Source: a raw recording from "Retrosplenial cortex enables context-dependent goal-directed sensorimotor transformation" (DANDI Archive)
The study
Thirsty head-fixed mice lick for water within 1 s of a 3 ms deflection of one whisker, rewarded only in one of two background noises (alternating every 20 trials); licking after a 10 ms tone is always rewarded. The authors ask how context changes the flow of cortical activity from sensation to movement.

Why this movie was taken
It is one of many sessions, a calcium-insensitive control for the calcium imaging. The awake male C57BL/6 mouse carries GFP (line inferred), so brightness changes reflect blood, movement or stray light, not calcium. One panel shows left dorsal cortex through the cleared skull as dF/F minus each pixel's 25th percentile, black -1.7% to white +5.8%. Anterior is right, lateral up, midline along the bottom; the top right corner is outside the brain and can flicker with movement. Pixels 27.8 µm; single cells not resolved. 200 frames, 0.15 s apart (15 raw frames averaged), 0 to 29.85 s; no haemodynamic, motion or bleaching correction applied for this clip. Events: 2.9 s whisker deflection in pink noise (rewarded context), lick ~3.4 s, water; 10.4 s tone, lick ~10.9 s, water; 19.8 s no-stimulus trial, no lick response; 27.2 s tone in brown noise (whisker not rewarded), lick ~27.7 s, water. Other movements are not listed.

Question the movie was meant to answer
Without a calcium indicator, does brightness change around stimuli, licks or at other times, and where?

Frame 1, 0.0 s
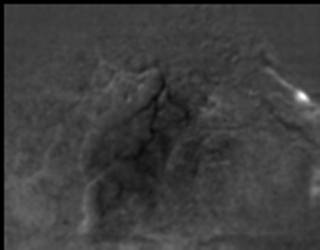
The dorsal cortex of this awake mouse holds GFP-filled cells beneath a branching net of surface arteries and veins. GFP's fluorescence does not follow calcium, so spiking should not brighten it directly. Haemoglobin absorbs both the excitation light and GFP's emission, however, so the tissue darkens when blood volume rises and brightens when it falls. In other work, active neurons and astrocytes signal arterioles to dilate, bringing in blood over about a second or more, and arousal and movement also change vessel tone across the cortex. The coming whisker deflection, tones and licks therefore test how much signal blood and movement can produce without a calcium sensor.

Before the first stimulus, blood is already unevenly distributed. The central and medial cortex, probably including parts of somatosensory cortex, lies slightly below its surroundings, with the deepest loss along a branching vessel. This fits locally raised blood volume, perhaps with a dilated artery, left over from earlier behaviour or spontaneous vasomotion. Bright rims beside dark lines on other vessels suggest the brain also sits slightly displaced from its usual position, while the bright streak at the anterolateral edge is probably a movement or edge effect. One frame cannot separate vessel dilation from displacement.

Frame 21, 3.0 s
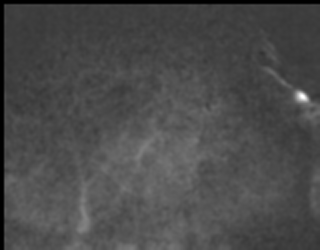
Blood drains from the central cortex before the whisker is touched. The deficit along the branching vessel fades within about half a second, leaving a weaker, broader darkening over posterior and medial cortex at about 1.1 s. By 2 s the central region has instead risen above its surroundings, and medial cortex follows. A segment of the vessel that was darkest is now a bright line. It changed gradually, while vessel edges were at their faintest, which favours an artery that was dilated and has since narrowed, so its haemoglobin absorbs less light. Arteriolar muscle is probably regaining tone as an earlier bout of arousal or movement wears off; spontaneous vasomotion could do the same.

The mouse then probably makes a small movement just before the touch. Vessel edges return at 2.5 s, peak at 2.7 to 2.9 s and nearly vanish at 3.0 s, while the anterolateral streak flares and central cortex briefly dips. A forked posteromedial vessel has also been brightening since about 2.1 s.

Both changes start before the deflection at 2.9 s, and that touch is too recent for a blood response, so none of this is evoked by it. The slow rise could still pass for activity in calcium imaging.

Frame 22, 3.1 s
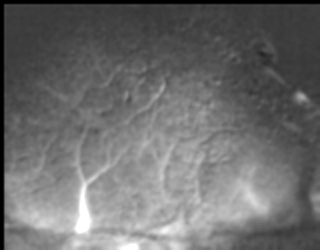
The brain and its surface vessels shift abruptly about a quarter of a second after the whisker touch and before the registered lick. Within one 0.15 s step, medial and frontal cortex brightens by about 2.5%, against about 1% over whisker cortex. A forked vessel, widening like a vein toward the midline sinus, goes from faintly bright to saturated, and many finer branches appear.

Arteriolar dilation is too slow for this and would darken the tissue. More likely the mouse has begun to move, tensing its body or jaw to lick. In other work, abdominal contraction raises pressure in the skull and moves the brain, and GFP over visual cortex brightens by about 1% as mice start to run (PMC12119086); here bracing might squeeze blood from thin-walled veins and unmask GFP. Light-dark pairs along anterolateral vessels support displacement but are still weak beside the broad brightening. A focus change or stray light could also brighten vessels, since their baseline is low.

No isolated whisker-area spot stands out. The artery's earlier brightening was a separate process: it built over about two seconds, with vessel edges weak and the forked vein unchanged at first, so the narrowing reading still holds.

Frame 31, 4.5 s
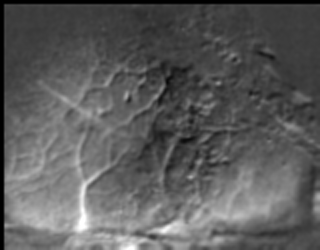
Blood is probably flooding the central cortex, the first slow change timed as a response to this trial. The tissue begins to dim by about 3.5 s, around the first lick, and keeps darkening to 4.5 s, some 1.6 s after the whisker touch and 1.1 s after the lick, which suits arteriolar dilation. Touch, licking, reward and arousal could all contribute, and the territory is too broad to assign to the whisker area alone. Posterior and frontomedial cortex stay brighter.

Displacement follows a different course. Light-dark vessel edges build until about 3.75 s, relax, then jump again at 4.35 s, so the brain stays shifted during licking and is jolted a second time. Lateral cortex dips and recovers with the first of these shifts, so the earliest dimming is probably partly mechanical. A dark branching path runs through the deepest loss beside vessels that stay bright. It may be a dilating artery, since its line has been losing brightness since about 3.6 s, but at this moment much of the dark-bright pairing is displacement. The forked vein loses some brightness near the midline, perhaps as it refills or moves partly back.

The similar darkening at 0 s now looks more like earlier arterial dilation. In calcium imaging, this would mimic or mask a fall in activity.

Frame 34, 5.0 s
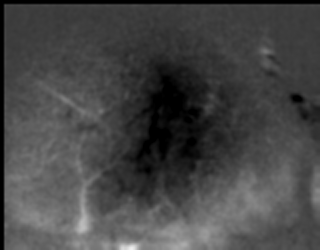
The mouse's brain snaps back toward its resting position, exposing how much blood the central cortex has gathered. The vessel edges soften at 4.7 s, sharpen again at 4.8 s, then nearly all vanish within one 0.15 s step, which fits a posture or licking movement ending after a brief wobble. The bright flare at the anterolateral edge builds and collapses over the same steps, so it is probably movement or stray light rather than blood.

Central cortex blackens in that same step, too abruptly for dilation alone. Brightening during the displacement was probably masking a slower rise in blood volume, so the 4.5 s note likely understated it. What remains, 2.1 s after the touch, is a broad loss along the same branching artery as at 0 s, strengthening the dilated-artery reading. It now reaches further forward and laterally, between whisker cortex and the approximate tongue and jaw sensory area, which would suit blood drawn by licking. The forked vein dims but stays above baseline, perhaps still incompletely refilled. In calcium imaging, this sudden drop could pass for synchronous silencing.

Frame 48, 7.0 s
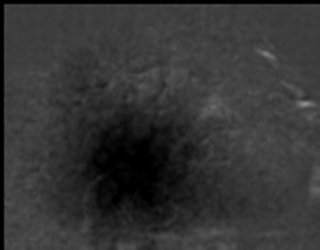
The blood-rich territory spreads from anterolateral to posterior and medial cortex, while the brain is pushed the other way. The darkening reaches its fullest depth at about 5.1 s. Vessel edges strengthen from 5.7 s, persist through 6.3 s and weaken sharply by 6.5 s, with their light and dark sides largely reversed from those during licking. This looks like a recoil or a different posture, so the calm at 5.0 s was only a pause.

Central darkening broadens toward the midline between 5.3 and 6.3 s. As the edges vanish, the lateral part lightens over the next half second, and a smoother posterior and medial patch remains and deepens again by 7.0 s. The lightening starts with the resettling, so it is probably partly mechanical. The branching path lightens less than the tissue around it and still stands out faintly as a dark line, so the artery is probably still partly dilated while the diffuse loss moves. A similar order followed the darkening at 0 s, suggesting that neighbouring territories fill in turn.

The forked vein dims, briefly brightens near 5.6 s, and falls close to baseline by 6.6 s, consistent with refilling plus lost displacement. In calcium imaging, this could mimic suppression spreading across cortex.

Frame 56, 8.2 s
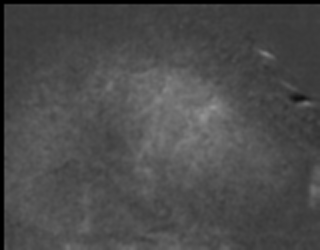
Blood drains from posterior and medial cortex with no registered stimulus or lick. The dark patch holds and broadens slightly until 7.5 s, then lightens quickly. By 8.2 s it is almost gone, and central to anterolateral cortex has risen above baseline. Recovery leads on that side, leaving a fading remnant posteriorly and medially, so blood clears last where it lingered longest.

The vessel edges stay weak and steady throughout, unlike during the sudden shifts, and the branching artery changes from a dark to a bright line, which favours falling blood volume as arterioles regain tone. The change from 7.5 to 8.1 s, about 2% centrally, is steep for vessels alone, but lateral and frontal cortex rise in step with it; a field-wide pulse in blood or brightness may be added to the local clearing. The anterolateral spot darkens too slowly to explain it.

This repeats the darkening and rebound of the first 3 s, about 6 s later. The post-touch darkening may therefore belong partly to spontaneous vasomotion, which in awake mice runs at about 0.05 to 0.25 Hz in intermittent bursts (PMC12361817), making my earlier attribution to the trial less certain. In calcium imaging, the rebound could pass for broad activation before the tone.

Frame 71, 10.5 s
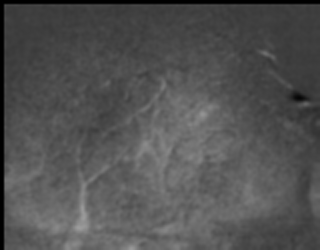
Lateral cortex takes up blood and partly clears again before the tone sounds. It darkens mainly between 8.7 and 9.0 s in a band running from posterolateral cortex forward to the approximate tongue and jaw sensory area, where the fall from 8.4 s is largest, about 2%. Only its posterolateral end, near whisker cortex, drops clearly below baseline, because the anterior end started brighter; that patch is deepest near 9.3 s and mostly faded by 10.2 s. Vessel edges stay weak as the band forms, favouring dilation over displacement, although the onset is quick for vessels alone. Unrecorded whisking or mouth movement could have driven it. The medial part of central cortex and its branching vessels change least, so neighbouring territories do not all fill together. This new site and short interval weaken my 8.2 s suggestion of one cycle near 0.1 Hz.

The brain then shifts again. Within about a quarter of a second of the tone, by 10.5 s and before the registered lick, medial and frontal cortex brightens and the forked vein stands out, as after the whisker touch but so far less strongly. The vein had brightened faintly at 9.6 to 9.8 s but was back at baseline by 10.1 s, so this surge follows the tone. Recurrence with a different cue favours preparatory movement over a touch-specific response. In calcium imaging, this could pass for sensory or motor activation.

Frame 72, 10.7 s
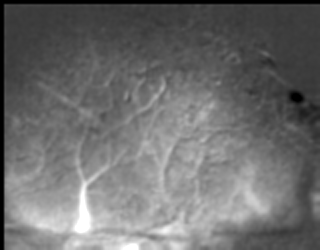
The tone trial now brings the same abrupt brain and vessel shift as the whisker touch, at nearly the same delay: about a quarter of a second after the cue and before the registered lick. In one 0.15 s step, medial, posterior and frontal cortex brightens, the forked vein saturates toward the midline sinus, and fine branches emerge across the hemisphere. My 10.5 s note called this weaker, but that frame had caught only its beginning.

Because touch and sound share this pattern, the mouse's preparation to lick is the likelier cause. Bracing probably raises pressure in the skull and moves the brain, perhaps squeezing thin-walled veins most where they join the sinus. Dark flanks beside some bright vessels support displacement, though a focus change could contribute. No isolated posterolateral patch suggests a sound-specific response. In calcium imaging, this could pass for medial and frontal activation leading to the lick.

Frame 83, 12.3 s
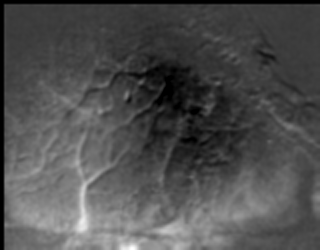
Blood floods the central cortex again, now in a tone trial, so this response does not need a whisker touch. The tissue is dimmer by 11.7 s, 1.3 s after the tone and 0.8 s after the lick, and by 12.3 s the loss is deep and joined to a dark branching path. The territory resembles that at 4.5 to 5.0 s, and the delay fits arteriolar dilation. Licking, reward and arousal are common to both trials and probably drive it, perhaps through orofacial sensorimotor cortex. Recurrence after a second lick makes a trial-related origin likelier than my 8.2 s note allowed, though two trials cannot exclude vasomotion.

Movement overlaps it: light-dark vessel edges sharpen until about 11.4 s, soften by 12.0 s and partly return at 12.3 s. The steep final darkening therefore probably includes a brain shift. The forked vein dims and narrows, suggesting refilling or partial return, while frontomedial cortex stays bright. In calcium imaging, this could pass for central suppression after licking.

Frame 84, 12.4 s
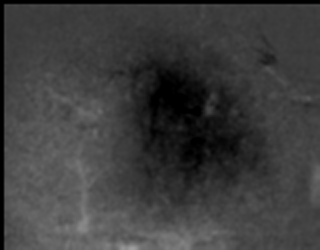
The mouse's brain snaps back toward its resting position, uncovering a broad pool of blood in central cortex. Within one 0.15 s step, nearly all the light-dark vessel edges vanish, the forked vein loses more than half of its extra brightness but stays about 2% above baseline, and frontal cortex loses most of its own, while the central territory blackens and extends smoothly forward and toward the midline. Vessels cannot dilate that fast, so displacement was probably masking a blood volume rise already under way.

The same unmasking came 2.1 s after the touch; here it comes at nearly the same delay after the tone, suggesting that both trials share a movement, perhaps the end of a licking or bracing bout. The dark branching path noted at 12.3 s mostly fades with the edges, so much of its contrast was displacement, though faint dark lines remain where the artery runs. The smooth remainder, which covers the approximate tongue and jaw sensory area, fits blood spread through small vessels within the tissue. In calcium imaging, this could pass for abrupt silencing after reward.

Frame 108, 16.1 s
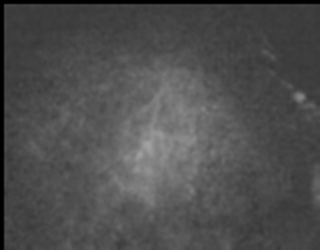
The cortex passes through two waves of blood after the tone. Between 12.4 and 13.7 s the central pool lightens laterally and the darkening shifts toward the midline, much as after the whisker touch, while vessel edges flicker weakly. A second, shallower but wider loss then builds from about 13.8 s. By 14.7 s it covers posterior, lateral, medial and frontal cortex, over 5 square millimetres and the widest of the clip so far, sparing a central strip. Vessel edges are at their faintest, so this is blood rather than movement.

The branching artery in that strip has already changed back from dark to bright, so it has probably narrowed while blood volume is still high elsewhere. Blood may be lingering downstream, or other territories may dilate later. The forked vein dims only as much as the cortex around it, so it shows no separate filling.

By 15.5 s central cortex and its branching vessels exceed baseline, and by 16.1 s the brightening is broader and the wide loss gone. Arterioles probably regained tone and overshot, though a brief return of vessel edges at 16.2 s and the anterolateral spot's fading and return suggest some movement.

Clearing 5 to 6 s after both cues makes a trial-locked response likelier than the vasomotion I favoured at 8.2 s. In calcium imaging, this could pass for suppression in two waves, then late activation.

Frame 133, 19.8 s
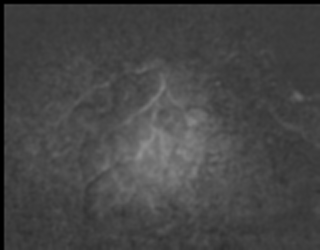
Central cortex stays relatively low in blood for nearly four seconds while no cue or lick is registered. The broad brightness at 16.1 s shrinks by 17.2 s, partly returns at 18.6 s and falls again at 19.2 s, but the centre never darkens into a blood-filled pool. These swings take in most of the cortex together and last about two seconds each. They probably reflect changing vessel tone or slight movement; single breaths would be too fast.

A small posterolateral patch near whisker cortex dips just below baseline at about 17.9 s, in the place that darkened most at 9.3 s but much more weakly. This suggests that the territory can fill slightly on its own, perhaps with unrecorded whisking.

Fine branches stand out more sharply by 18.6 to 19.8 s, probably because narrowed arteries hold less haemoglobin. Light-dark edges appearing on a posteromedial vessel from 19.2 s suggest a slight shift too, so narrowing is not certain.

The lack of flooding supports a link to licking trials. The "overshoot" I described at 16.1 s may simply be the resting state, because the 25th-percentile baseline is pulled down by the dark periods. The no-stimulus trial is only now beginning, so these changes precede it; in calcium imaging they could pass for sustained central activity.

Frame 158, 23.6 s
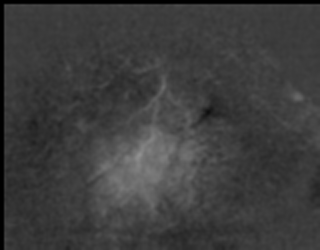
The mouse's cortex goes through the no-stimulus trial without the licking response: central cortex stays relatively low in blood, with no central flooding 1 to 2 s after trial start and no sustained flash of the forked vein or field-wide vessel edges. Vessel edges strengthen only faintly for a moment at about 20.0 s. This strengthens the link to licking, reward or arousal, although one trial cannot separate them.

Resting tone still fluctuates. Central and posterolateral cortex brightens by 21.0 s, dims by 21.6 s and brightens again by 22.4 to 22.9 s. These waves last 1 to 2 s and cross most of the cortex together, too slow for single breaths, so a changing body state or slight movement probably adds to vessel tone. A dark streak comes and goes at the anterolateral edge, supporting a small shift.

Blood then probably starts to gather locally. A small dark spot just anterolateral to the bright centre, near the approximate tongue and jaw sensory area, appears by 22.5 to 22.9 s and deepens into a short streak by 23.6 s, probably a dilating arteriole, while lateral and posterior cortex dims. Unlisted mouth or whisker movement or spontaneous vasomotion could drive this; in calcium imaging, it could pass for local suppression.

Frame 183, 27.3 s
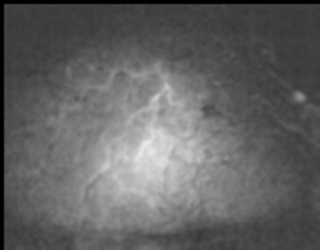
The mouse's cortex brightens in two steps around the brown-noise tone, and the first comes before it. At about 26.9 s, some 0.3 s before the tone, central cortex gains about 1.6% and whisker cortex about 1.4% within 0.3 s, with vessel edges weak and the forked vein quiet. It partly subsides, so it resembles the earlier resting swings but is stronger, perhaps a change in vessel tone, slight movement or anticipation.

The second step follows by 27.3 s, within about a quarter of a second of the tone and before the registered lick. Central cortex becomes brightest, posterior, medial and frontal cortex follow, and lateral branches emerge. Blood leaving through arteriolar constriction would be too slow, so this is probably the start of the bracing movement seen before earlier licks. A dark flank on a posteromedial vessel supports displacement. The forked vein is not saturated and the midline stays dark, so this may be an early stage, as at 10.5 s.

Until 26.7 s central cortex stayed relatively low in blood, while its surroundings dimmed and brightened over about a second. The small dark spot near the tongue and jaw area persists and deepens slowly against its surroundings, supporting my 23.6 s suggestion of local blood gathering, though slow drift could add to it. In calcium imaging, the pre-tone rise could pass for anticipation and the second step for sensory or preparatory activation.

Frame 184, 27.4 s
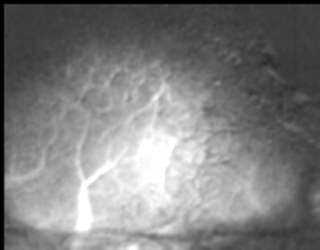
The full abrupt shift now arrives in the brown-noise trial, about a quarter of a second after the tone and before the registered lick, as in both earlier licking trials. In one 0.15 s step, medial, posterior and frontal cortex brightens, and the forked vein saturates toward the midline sinus while its tributaries emerge. Touch, tone and both noises share this pattern and the no-stimulus trial lacked it, so preparation to lick remains the likeliest cause.

The vessel with a dark flank at 27.3 s was one arm of this vein. Its dark side has brightened too, so I now think sideways displacement explains less there; blood squeezed out by bracing, or a focus change, fits better. New light-dark spots in anterolateral cortex still support displacement.

Central cortex saturates because the movement adds to low resting blood volume, so its sharp border is not evidence of an active area. In calcium imaging, this could pass for strong activation before licking.

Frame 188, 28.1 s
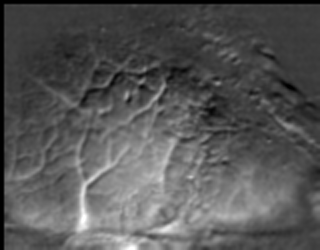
The mouse's licking movement takes over from the first surge, sliding the brain further sideways as the broad brightening fades. Central and lateral cortex dims from 27.6 s, just before the registered lick, while medial and frontal cortex is still at its peak and follows slightly later. By 28.1 s, 0.9 s after the tone, posterolateral cortex is down to baseline, while central and frontomedial cortex stays above it. The earliest fading is too soon for much arteriolar dilation. It could be squeezed vessels refilling as bracing eases, or a focus change; dilation could contribute by the end.

Light-dark vessel edges strengthen throughout, most along a posterolateral vessel and the anterolateral margin, so part of the lateral loss is probably displacement and cannot be read as returning blood. Even so, the broad brightening peaks before the edges do, so sideways displacement alone cannot explain it. The forked vein narrows and dims but stays bright, probably only partly refilled. The saturated central patch resolves into a branching vessel, supporting the view that it was not a sharply bounded active area. In calcium imaging, this could pass for brief activation ending as licking begins.

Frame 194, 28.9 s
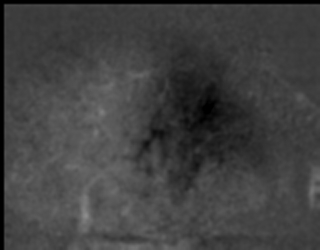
Blood floods the central cortex again, this time mostly with the brain close to its resting position. Nearly all vessel edges vanish between 28.4 and 28.5 s, 1.3 s after the tone and not about 2 s as before, so the shared timing I suggested at 12.4 s is not fixed. The forked vein fades more slowly, still about 2% above baseline at 28.8 s, fitting gradual refilling. Lateral and posterolateral cortex rebounds to about 1.6% as the brain resettles, showing that its loss at 28.1 s was largely displacement.

The small dark spot present since about 23 s, near the approximate tongue and jaw sensory area, now becomes the start of a darkening that spreads over the next 0.4 s. A dark branching path emerges beside it by 28.9 s, 1.2 s after the lick. Its line already stands out from the tissue at 28.5 to 28.8 s, before the surrounding cortex falls below baseline and with edges weak, favouring dilating arteries and reviving the reading I doubted at 12.4 s. Faint edges at 28.8 s mean a small shift probably contributes.

Flooding after all three licks, in both noises, links it to licking, reward or arousal rather than context. In calcium imaging, it could pass for central suppression after the lick.

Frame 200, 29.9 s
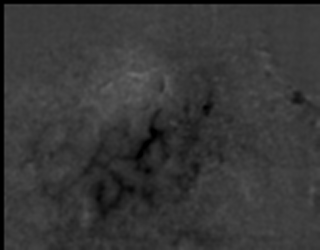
The arteries of central cortex probably stay dilated as the diffuse pool around them fades. The pool deepens to about 29.4 s, 2.2 s after the tone, while a dark, looping network extends into posteromedial cortex. In other work, the mouse's pial arterioles interconnect in loops through anastomoses (PMC6026131), so this network is probably arterial. Its lines stay dark with few bright partners at 29.9 s, strengthening the dilation reading.

Much of the diffuse loss lifts between 29.4 and 29.7 s, laterally and anteriorly first, leaving posterolateral cortex slightly bright and the centre still dark. The rise spans most of the cortex, and vessel edges hardly change, so it resembles the field-wide swings seen at rest added to local clearing. The anterolateral spot's switch from bright to dark came just before, so a small brain shift cannot be excluded. The forked vein settles near baseline. At 14.7 s the arteries had narrowed while tissue stayed dark; here the lines outlast the pool, so the order is not fixed, and the clip ends before clearing.

Without a calcium sensor, licking trials thus produced fast, widespread brightening, then central darkening spreading posteromedially, which calcium imaging could misread as activation followed by suppression.

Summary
The cortex holds GFP that does not report calcium, so its brightness here depends mainly on light absorbed by haemoglobin and on brain movement. All three licking trials shared two phases.

First, within about a quarter of a second of each cue, before the registered lick (3.1, 10.7, 27.4 s), medial, posterior and frontal cortex brightened and the forked vein stood out. The brain then shifted in nearly the same direction each time. Bracing to lick probably moved it and squeezed blood from veins.

Second, about 1 s after the lick, central cortex darkened, probably as arterioles dilated (4.5-5.0, 12.3-12.4, 28.9-29.4 s), beginning near the approximate tongue and jaw sensory area. After the first two licks the loss then occupied posterior and medial cortex, with a wide second wave at 14.7 s, and cleared 5-6 s after the cue (8.2, 16.1 s); the clip ends before the third clears. Brain shifts masked or sharpened some of these changes.

The no-stimulus trial (19.8-23.6 s) showed neither phase, only smaller fluctuations.

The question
Yes: brightness changes strongly without a calcium indicator. The movie shows clearly when and where, but only partly why.

Fast brightening after cues covers medial, posterior and frontal cortex (3.1, 10.7, 27.4 s). Darkening after licks is central, then posterior and medial (5.0, 7.0, 12.4, 29.4 s). Changes also occur away from registered events: darkening at 0 s, a small movement just before the touch (2.7 s), a lateral band at 9.3 s, fluctuations at 21.0-22.9 s and a rise 0.3 s before the last tone (26.9 s).

Every cue here led to a lick, so this clip cannot separate sensation, movement, reward and arousal. Other recordings help: this mouse shows the same fast vein and cortex pattern with no registered event, and another GFP mouse shows it before an uncued lick, favouring movement. This mouse also shows frontal darkening without a registered lick, so darkening is not specific to licking. Three licking trials and one no-stimulus trial cannot establish a context effect. Blood and displacement remain mixed without correction.

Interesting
1. The forked vein brightens before each registered lick (3.1, 10.7, 27.4 s). Bracing may empty veins through raised intracranial pressure; a focus change could look similar. Recurrence: fairly sure; cause: unsure. Test with abdominal EMG, intracranial pressure and two-photon vein diameter.

2. The central branching path is bright at 27.3 s and dark at 29.9 s, suggesting an artery that switches from narrow to dilated. Diffuse darkening can outlast it (14.7 s) or fade first (29.9 s), so surface arteries and tissue blood volume may be partly decoupled. Moderately sure, because movement overlaps. Test with motion-corrected two-wavelength reflectance and arteriole diameter.

3. A lateral band from near whisker cortex toward the tongue and jaw area darkens and partly clears before the second cue (about 8.7-10.2 s), with weak vessel edges; its posterolateral end dips again faintly at 17.9 s. Whisking, mouth movement or spontaneous vasomotion could dilate it. Low confidence in the cause. Test by filming whiskers and mouth, mapping whisker cortex and checking whether the band follows movement across sessions.

